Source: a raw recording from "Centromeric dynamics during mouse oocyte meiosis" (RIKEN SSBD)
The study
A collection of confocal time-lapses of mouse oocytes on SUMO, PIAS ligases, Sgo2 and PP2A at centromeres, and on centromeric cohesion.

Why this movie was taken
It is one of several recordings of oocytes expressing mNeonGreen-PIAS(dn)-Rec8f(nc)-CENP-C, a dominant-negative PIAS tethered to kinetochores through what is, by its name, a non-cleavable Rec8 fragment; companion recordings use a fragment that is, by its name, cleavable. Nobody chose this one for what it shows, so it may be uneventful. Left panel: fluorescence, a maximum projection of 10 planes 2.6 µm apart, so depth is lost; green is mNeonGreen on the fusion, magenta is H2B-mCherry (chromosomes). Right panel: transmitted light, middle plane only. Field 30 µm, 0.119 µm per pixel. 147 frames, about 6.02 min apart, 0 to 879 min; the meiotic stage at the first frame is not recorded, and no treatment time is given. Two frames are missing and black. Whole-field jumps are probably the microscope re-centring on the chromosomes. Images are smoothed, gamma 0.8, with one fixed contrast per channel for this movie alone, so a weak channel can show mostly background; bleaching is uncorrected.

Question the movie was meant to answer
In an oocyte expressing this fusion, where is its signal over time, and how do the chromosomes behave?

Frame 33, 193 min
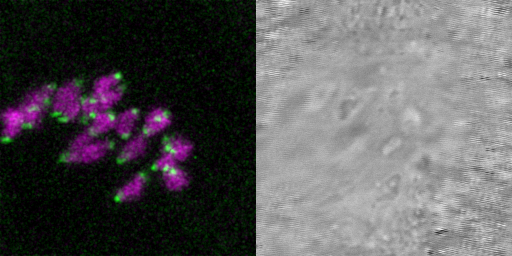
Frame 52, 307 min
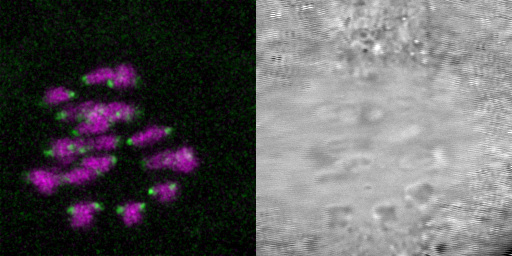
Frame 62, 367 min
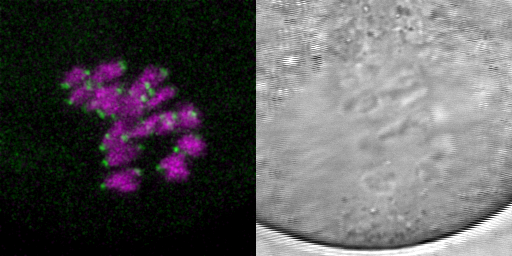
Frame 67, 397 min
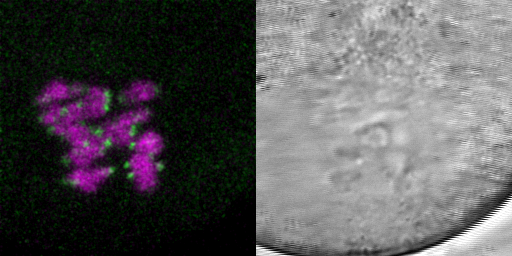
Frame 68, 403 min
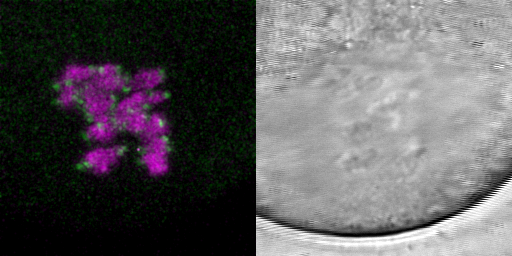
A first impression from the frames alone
Bivalents look bioriented for hours but do not congress: orientation and equatorial positioning come apart. Seen: at 199 min the bivalents form a band. By 223 to 229 min they are spread over about 20 µm along the spindle axis, and they remain scattered at 271 to 325 min. Through this period many lie parallel, with fusion foci at opposite ends, as expected of bivalents pulled toward both poles. Known: bioriented bivalents normally settle near the equator, helped by plus-end-directed motors such as CENP-E and chromokinesins, and SUMO-2/3 is reported to help CENP-E localise to kinetochores in cultured cells. Guess: local dominant-negative PIAS could weaken this centring force while leaving biorientation and cohesion intact, a congression effect rather than the cohesion effect the construct seems designed to test. Injection stress, phototoxicity, a wide or multipolar spindle, or normal variation could look the same.

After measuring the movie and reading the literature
Paired egg chromosomes line up before gathering
In this mouse egg the paired chromosomes lay parallel, as if pulled from both ends, for about two hours while still spread along that direction, then drew together about an hour before dividing; only one of five other eggs clearly did the same, and none lacked the injected protein, so its role is untested.

The tests that would settle the cause could not be run: no movie lacks the fusion, microtubules were not imaged, and depth is lost. What follows concerns six oocytes, all carrying dominant-negative PIAS.

A bivalent in meiosis I must point its homologous kinetochores at opposite poles and also sit midway between them. In L12 the first is seen without the second for about two hours. At 199 min the chromosomes form a band (axial extent 10.5 µm, transverse 18.4). They re-spread to 14-18.5 µm along the axis until about 343 min. In four frames, 11-14 readable focus pairs of 20 share a direction within a median 5-6°, while midpoints scatter as widely along the axis (SD 4.4-5.1 µm) as across it (4.5-4.8). Bivalents far along the axis are no less stretched.

'Do not congress' is too strong. The set compacts to 10.7 µm by 367 min, with a rebound to 13.0 at 379, and homologues have separated by 440 min. Yet the transverse spread shrinks as well, leaving a ratio of 0.88-0.95 in the last hour. Compaction is shown; a true plate is not.

Could the projection produce this? A flat round plate would need 68-88° of tilt, and one frame cannot be fitted at all, so a simple tilted plate is unlikely. A thick or irregular set with some tilt remains possible, and the sudden band at 199 min may itself reflect a turn.

The mismatch is clear in L12 and one of five others, L9. L33, with the cleavable fragment, shows a milder form. L24 is scattered but its orientation is weak. L41 is weak. L6, same construct and day as L12, holds a tight plate, at 0.43-0.48 and then 0.64 just before anaphase. It shows that the measurement can find a plate, and it argues against a strong effect of the fusion. Anaphase comes about 7.1 h after condensation in L12, among rough estimates of 5.9-8.4 h.

Slow, variable gathering is the simplest reading. The nearest paper opened, PMC12457643, describes a belt, then stretching with spindle elongation, then alignment. Its controls are aligned at 5 h, when L12 is not, so non-specific slowing by injection, imaging or kinetochore-bound fusion is plausible. A tendency for less stretch away from the spindle centre agrees with its inner/outer difference, but only one of four tests reached p = 0.04.

SUMO ligase involvement in congression is known in worm oocytes (PMC5222697), and Aurora B SUMO-site mutants misalign mouse chromosomes (PMC11496499). New here is only the projected mismatch in L12 and L9. The source paper could not be reached; the record is silent. Tracking all bivalents in 3-D against the tether without PIAS would decide.

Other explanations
1. Local PIAS/SUMO loss weakens centring (first reader). For: 3 of 4 nc oocytes (L12, L24, L9) have prolonged scatter; SUMO/PIAS is needed for congression in worm oocytes (PMC5222697). Against: L6 with the same fusion forms a plate; only 2 of 4 nc oocytes also show clear orientation; cleavable-fragment oocytes carry the same PIAS(dn) in meiosis I and scatter less or overlap; no PIAS-free control. About 10%.
2. Excess CENP-C fragment or bulky Rec8 fusion disturbs kinetochores independently of PIAS. For: it sits at kinetochores. Against: L6; no dose series. About 10%.
3. Projection of an oblique, thick or irregular spindle. For: maximum projection without depth; the abrupt compaction at 193-199 min and re-spreading could be a turn; round bivalents often lie on the outline, as on a belt rim (my reading). Against: required flat-disc tilt 68-88°, one shared axis, bivalents not visibly foreshortened. About 18%, and a partial contribution is likely.
4. Segmentation, selection or display artefact. Two methods agree and L6's plate is recovered. About 2%.

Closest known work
Nearest opened: PMC12457643 (passages), mouse oocytes with reduced KIF11. Same: prometaphase belt, stretching during spindle elongation, then equatorial alignment; inner bivalents stretch where outer ones do not; alignment scored when two principal components explain >0.90 of 3-D variance. Differs: perturbation, controls, 3-D data. Left as new: only a two-hour projected mismatch in L12 (and L9) with this fusion, cause unknown.
PMC5222697 (passages): worm oocytes need GEI-17/PIAS for congression through chromokinesin KLP-19. Same idea as the guess; differs in holocentric worm, ring complex, whole-cell depletion.
PMC11496499 (passages): mouse oocytes with Aurora B SUMO-site mutants, or ginkgolic acid, misalign chromosomes. Differs: abnormal spindles, fixed cells, no tethered PIAS.
PMC12214816 (passages): MPS1 inhibition delays spindle bipolarisation and misaligns chromosomes.
PMC7253481 (passages): meiosis I attachments need a considerably long time to stabilise.
PMC1762334 (abstract only): human cells lacking PIASgamma form normal metaphase plates, against the guess.

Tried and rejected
Watershed blobs merge overlapping bivalents (often 11-20 found, 20 expected), so centroid SDs were checked with hand-read pairs in four L12 frames; this was not done in other movies. Tested whether off-equator bivalents are less stretched: no correlation with axial distance. Tested a tilted flat plate: implausible angle, under a round-disc assumption. Edge-touching frames were excluded from comparisons, which thins early L24 (6 of 10) and L41 (5 of 10). An earlier draft counted L24 as a clear repeat; its low coherence does not support that. It also gave L6 as 0.43-0.48, leaving out 0.64 in the last half hour. Structure from motion was considered, not run. L15 and L52 were not opened (five-movie limit).

